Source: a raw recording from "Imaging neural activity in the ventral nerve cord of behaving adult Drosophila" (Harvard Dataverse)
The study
The authors open the dorsal thorax of tethered adult female flies to image nerve cord neurons by two-photon microscopy while the flies move on an air-supported ball.

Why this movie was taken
It is one of many trials collected to find what Moonwalker Ascending Neurons (MANs), which project from nerve cord to brain, encode; their natural activity was unknown. Genotype MAN > GCaMP6s, tdTomato; a dorsal and a ventral pair are labelled. Left: x-z cross-section of axons in the neck connective (depth vertical); cyan GCaMP6s (calcium), red tdTomato (activity-independent), white both. Cyan rising relative to red reports calcium; shared shifts or changes suggest tissue motion, which is not corrected. Spots are not individually identified and may include other axons; fly left/right is unrecorded. Right: infrared side view, one snapshot per frame, so steps and walking direction are not resolved; yellow is a computed tint for pixels that moved during that frame; black where video is missing (before 0.8 s). 300 frames, 0.821 s apart, 0-245.4 s; each averages 2 scans, smoothed. 0.104 µm/px horizontally; depth and camera scales unknown. No air puff detected; no control group.

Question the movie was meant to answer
Does calcium in these axons change over the trial, and does any change relate to the fly's movements?

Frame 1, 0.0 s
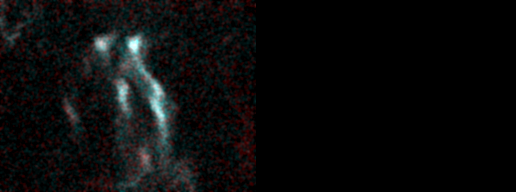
Moonwalker Ascending Neurons carry signals from the nerve cord through the neck connective to the brain, so a cross-section of the connective samples messages the body sends upward. In earlier genetic work, MANs were linked to backward walking, probably by suppressing forward walking, but what they report naturally was unknown. When an axon fires, calcium enters through voltage-gated channels and binds GCaMP6s. This sensor is slow, so bursts should appear as rises lasting seconds rather than as single spikes. tdTomato fills the same axons regardless of activity, which lets a true calcium rise be separated from tissue shifting as the fly moves.

Two compact dorsal profiles lie side by side about 3 µm apart, plausibly the dorsal MAN pair. A second pair of profiles with nearly the same spacing lies deeper and displaced to one side. Because each image averages two scans, these are probably the same two axons caught again after the connective shifted, rather than separate ventral MANs. GCaMP6s exceeds tdTomato in both axons, more in one than in the other, and is weak in a faint lateral axon. These differences could reflect resting calcium or merely unequal expression, so this frame gives a starting level, not evidence of firing. Without video yet, the fly's behaviour is unknown.

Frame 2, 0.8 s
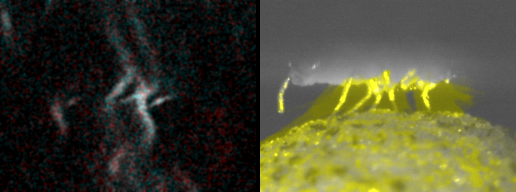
The fly is moving vigorously, and its movement mechanically displaces the neck connective. Its legs have swept through most of the space between body and ball, and the ball's surface has moved almost everywhere, consistent with the fly driving it by walking, although direction cannot be resolved.

In the connective, the central axon pair is drawn out into faint dorsal streaks and deeper, kinked segments instead of two compact profiles. GCaMP6s and tdTomato change shape together, so this is mainly tissue moving during the scan, probably as leg and thoracic muscles pull on the nerve cord and neck. The lateral axon is displaced too.

The bright segments show the two markers nearly balanced, less GCaMP6s-rich than 0.8 s earlier and without a new rise. That does not show the MANs are silent: GCaMP6s is still high in the segments that can be measured, while the smearing prevents each axon from being followed separately.

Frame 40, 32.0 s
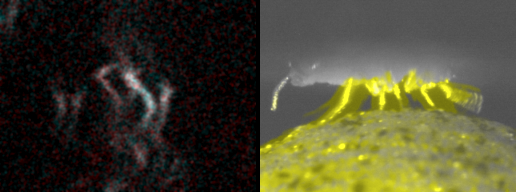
The central pair of axons, plausibly the dorsal MANs, passes from a high-calcium state to a low one and then fires again, and the changes do not simply follow walking. GCaMP6s mostly matches or exceeds tdTomato until about 13 s, including 9.8 s, when an end leg pair, probably the forelegs, reaches beyond the body while the ball moves little. Calcium then falls through a pause at 14.0–14.8 s and reaches half of tdTomato at 15.6 s, just as vigorous movement resumes. It decays with a time constant of about 2 s, so the drive may have stopped shortly before the pause, leaving the slow sensor to relax.

Calcium stays low until 27.9 s, although legs and ball move strongly in most samples at 15.6–20.5 and 23.0–25.4 s. Between 27.9 and 28.7 s GCaMP6s more than doubles relative to tdTomato in both axons, and it remains near balance at 32 s. The lateral axon stays nearly balanced, so displacement does not easily explain these changes.

Walking alone therefore does not set the signal. The rise at 28.7 s follows outstretched leg movement at 26.3–27.1 s and accompanies the return of vigorous movement, so a particular action or transition may drive these neurons.

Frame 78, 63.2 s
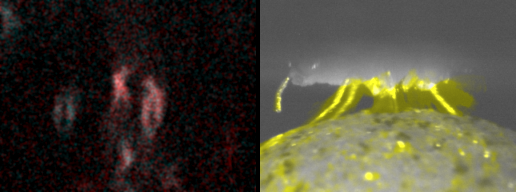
The central pair, plausibly the dorsal MANs, loses calcium in two steps, and neither loss fits a simple walking signal. GCaMP6s is still close to tdTomato at 32.8 s, when the fly has just paused, then falls to half of it by 34.5 s as the legs and ball move strongly again. It partly recovers by 38.6 s, fades during a pause with outstretched leg movement at 39.4–41.0 s, and stays below 0.4 of tdTomato at 41.9–46.8 s, although nearly all of those samples show vigorous movement.

Calcium is lowest, near a quarter of tdTomato, at 48.4–50.1 s. At 50.9 s it doubles within one sample as an end leg pair, probably the forelegs, reaches out while the ball barely moves. This partial recovery lasts through strong movement until about 56 s, is gone by 57.4 s with the movement unchanged, and returns only partly by 63.2 s.

The lateral axon keeps the two markers closer to balance throughout, so the swings are probably specific to the central pair, even though motion distorts their shapes. These neurons may follow a particular kind of movement, walking direction or slower internal state, none of which is resolved here. The pause before 41.9 s could contribute to the low value there, but not readily to the continued low calcium afterward.

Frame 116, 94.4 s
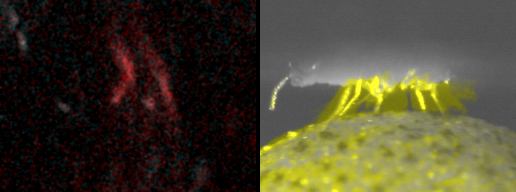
The central axons, plausibly the dorsal MANs, stay in a low-calcium state through nearly half a minute that includes much vigorous movement. From 66 to 94.4 s tdTomato outweighs GCaMP6s in both axons, usually by two to four times, although the legs and ball move strongly except at about 70.6–76.3 s. During that pause calcium sinks to its lowest, near a fifth of tdTomato, while an end leg pair, probably the forelegs, sweeps and folds beneath the body, probably in grooming. Movement is vigorous again by 77.1 s. A small rise, to roughly half of tdTomato at 79.6 s, does not last.

The lateral axon stays near balance wherever it can be followed, so overall dimming or bleaching is an unlikely cause. At 94.4 s only a fragment of it remains.

Walking is therefore not sufficient to keep calcium high, and grooming-like leg movement is not either. Probably these neurons were initially driven by something else that has since subsided, such as a particular action, walking direction or arousal.

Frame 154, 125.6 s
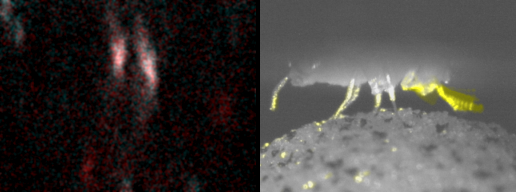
The central pair of axons, plausibly the dorsal MANs, fires in a strong burst lasting about ten seconds, breaking the low-calcium state. The fly is almost still at 97.7–100.1 s and tdTomato dominates both axons. Between 100.9 and 101.8 s, as the legs and ball start to move, GCaMP6s jumps more than fourfold relative to tdTomato, and it stays above tdTomato in both axons through 112.4 s, peaking around 109–111 s. It is back to about half of tdTomato by 114.9 s, with a decay constant near 2 s, so the drive probably stopped around 112 s, when the fly paused. The lateral axon hardly changes and tdTomato persists, so motion or general brightening is unlikely.

The burst spans mixed behaviour: little ball movement at 103.4–105.9 s, strong movement at 108.3–110.8 s, and an end leg pair, probably the forelegs, reaching beyond the body at 110.0 s. Calcium is low during the vigorous walking-like movement at 117–124 s. Outstretched leg movement at 124.7–125.6 s accompanies a partial recovery, to about two-thirds of tdTomato.

Brain-bound signalling is therefore probably tied to a particular action or transition, or to arousal. In later recordings MANs were most active during treadmill pushing and backward walking, and less during forward walking (PMC10076225), but neither can be identified here.

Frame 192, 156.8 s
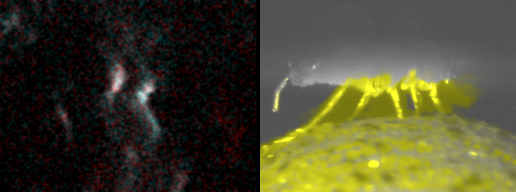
The central axons, plausibly the dorsal MANs, lose calcium, stay low for many seconds and then fire in a strong paired burst during a long bout of movement. The partial signal at 125.6 s is gone by 130.5 s, and tdTomato dominates both axons by about four to one while the fly stands almost still at 128.8–135.4 s. Movement begins at 136.2 s and is vigorous from 137.1 s, but calcium stays low through 142.8 s. It first rises at 143.6 s, when an end leg pair, probably the forelegs, reaches outward, then surges between 146.1 and 147.7 s. At 148.5 s GCaMP6s far exceeds tdTomato in both axons. It eases to near balance by 151–153 s, peaks again at 154.3 s, and is close to balance at 156.8 s.

Movement distorts the axons, but the lateral axon shows no matching rise and looks slightly tdTomato-rich at the end. This favours real calcium increases in the central pair.

The surge comes about 11 s after movement onset, yet itself takes only one to two seconds. Such a long lag with a steep rise is better explained by a particular action or change of walking direction within the bout than by sensor delay or a steady build-up, although slowly changing arousal could set the threshold.

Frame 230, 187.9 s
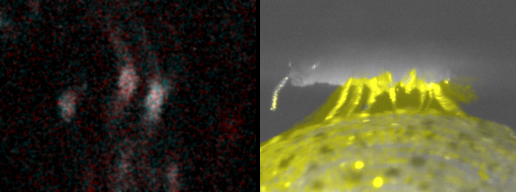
The central axons, plausibly the dorsal MANs, fire two brief paired bursts and then begin a third, weaker recovery, so their brain-bound signal changes within seconds. GCaMP6s falls to about a third of tdTomato in both axons by 161.7 s and is still low at 168.2 s, despite mostly strong leg and ball movement. Between 168.2 and 169.9 s it jumps above tdTomato, then fades to under a third by 175.6 s, across a pause at 173.2–174.0 s and into renewed movement. It jumps again by 177.3 s, peaks at 178.1 s and decays while the fly is still moving; by 183.0 s, with the ball still and an end leg pair folding beneath the body, perhaps in grooming, tdTomato dominates both axons. Movement resumes at 183.8 s, but calcium is lowest at 184.7 s and nears balance only at 187.9 s.

Both bursts decay with a time constant of about 2–2.5 s, so the axons' actual firing was probably brief. The lateral axon stays near balance wherever it can be followed, which supports real calcium changes in the central pair.

Low calcium while standing may partly be the tail of decay after firing stops. Because the bursts start and end within ongoing movement, particular actions or walking directions within bouts fit better than whole-body movement as such.

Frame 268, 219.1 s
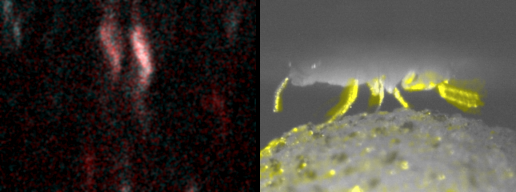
The central axons, plausibly the dorsal MANs, drop back to low calcium within about 5 s and stay mostly there through several walking-like bouts and the pauses between them, before both partly recover. tdTomato outweighs GCaMP6s about three to four times at 192.9–196.1 and 203.5 s, with legs and ball moving strongly, and at 210–213 s, with the ball nearly still. Small, short rises to about half of tdTomato or a little more occur at 197.8 and 205.2 s, while an end leg pair, probably the forelegs, is moving beyond the body, and at 214.2 s early in a vigorous bout. By 219.1 s GCaMP6s has doubled within one sample in both axons, to a little over half of tdTomato.

The lateral axon stays near balance where it can be followed, so the low state is probably real. One axon shows more GCaMP6s than its neighbour at 219.1 s, but by much the same proportion as when both are low, so this need not mean unequal firing.

At 219.1 s the end leg pair reaches out while the ball moves little, as at 50.9 and 124.7–125.6 s, when calcium also rose. But calcium was low during outstretched leg movement at 27.1 s. The drive may therefore be tied to some leg actions, or to the interruptions of walking in which they occur.

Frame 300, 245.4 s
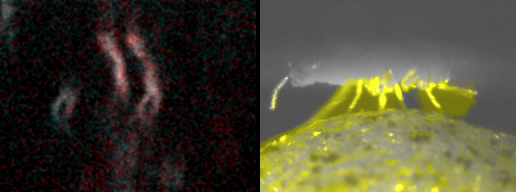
The central axons, plausibly the dorsal MANs, fire another strong paired burst and then return to low calcium as the fly stands still. The partial recovery persists at 219.9–221.6 s, and by 222.4 s GCaMP6s exceeds tdTomato along both axons, until 224.9 s. The fly stops at 225.7 s and stands almost still through 233.1 s, moving mainly an end leg pair, perhaps in grooming; calcium decays with a time constant near 2 s, and tdTomato dominates by 228.2 s. Movement is back by 234.7 s, but calcium stays low through 236.4 s. It recovers partly at 237.2–238.0 s, sinks again by 242.1 s although movement is vigorous, and is about two-thirds of tdTomato at 245.4 s. The lateral axon stays near balance, including at 224.1 s during the burst, which supports real changes in the central pair.

Unlike the start of the burst near 102–106 s, this one accompanies strong ball movement, so modest ball movement is not its signature.

Over the trial, calcium clearly changes: still samples are usually low, except during bursts or while calcium is decaying, and vigorous movement occurs with either level. The trigger remains unresolved, probably a particular action, walking direction or arousal.

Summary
Moonwalker Ascending Neurons carry signals from the nerve cord through the neck connective to the brain. Calcium entering active axons raises GCaMP6s relative to tdTomato, whereas tissue movement should shift both markers together.

The central pair, plausibly the dorsal MANs, was near balance or GCaMP6s-rich during most of the first 13 s, fell by 15.6 s, stayed low to 27.9 s and returned to balance at 28.7–32.8 s. Calcium was then low in both axons from 41.9 to about 101 s, with only partial recoveries, despite much vigorous movement. Strong paired bursts followed at 101.8–112 s, around 148 s with a second peak at 154.3 s, at 169.9 s, at 177–179 s and at 222–225 s. Between them calcium fell to a fifth to a third of tdTomato, decaying with a time constant of about 2–2.5 s. Weaker recoveries came at 125.6, 187.9, 238.0 and 245.4 s.

The lateral axon stayed near balance whether central calcium was high or low. Movement repeatedly displaced and distorted the connective, sometimes doubling the pair because two scans are averaged.

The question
The movie answers the question partly. Calcium almost certainly changes in the central pair: GCaMP6s far exceeds tdTomato at 109–111 and 223–224 s but is well below it at 100.1 and 230.6 s, without a matching change in the lateral axon where it can be followed. Equality of the two markers is set by the display, so only changes in their ratio matter.

The relation to movement is suggestive only. Median GCaMP6s/tdTomato was 0.36 when the ball was still and 0.47 when it moved strongly, and it barely correlated with the amount of ball movement (0.09–0.14 for lags up to 2.5 s). Strongly raised still samples were all within bursts or in their decay. More than half of strongly moving samples had low calcium. Vigour alone is therefore insufficient. Sparse snapshots, unresolved walking direction, uncorrected motion and uncertain cell identity prevent naming the trigger. In later recordings MANs were most active during treadmill pushing and backward walking, and less during forward walking (PMC10076225), which would fit bursts confined to parts of movement bouts.

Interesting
1. The two central axons rise and fall almost in lockstep (correlation 0.99 in 211 samples where both were traceable). One shows about 1.2 times the other's ratio in both high and low states, so the difference probably reflects expression rather than side-specific signals. They probably share an input or are coupled. I have high confidence in the shared activity and low confidence in its cause. Recording both axons during identified left and right turns could reveal any side-specific part.

2. The delay from movement onset to calcium rise varies widely: about 1 s after 27.9 and 100.9 s, about 3 s to a partial rise after 233.9 s, and about 11 s to the surge after 136.2 s. Each large rise is steep, within one to two seconds. This suggests discrete actions within bouts more than steady build-up, though arousal could set the threshold. I have moderate confidence in the timing and low confidence in the cause. Continuous leg tracking and ball velocity, aligned to calcium onsets across flies, would separate these.

3. When the ball moved little, samples with an end leg pair, probably the forelegs, moving beyond the body had about twice the calcium ratio of those without (0.60 against 0.28), although some, as at 27.1 and 73–75 s, were low. Such movement often comes early in pauses, before earlier calcium has decayed, so the link may be indirect, and another trial of this line showed only a weak, inconclusive difference. I have low confidence. Scoring pushing, reaching and grooming separately in continuous video, then evoking grooming with dust or optogenetics, could test it.

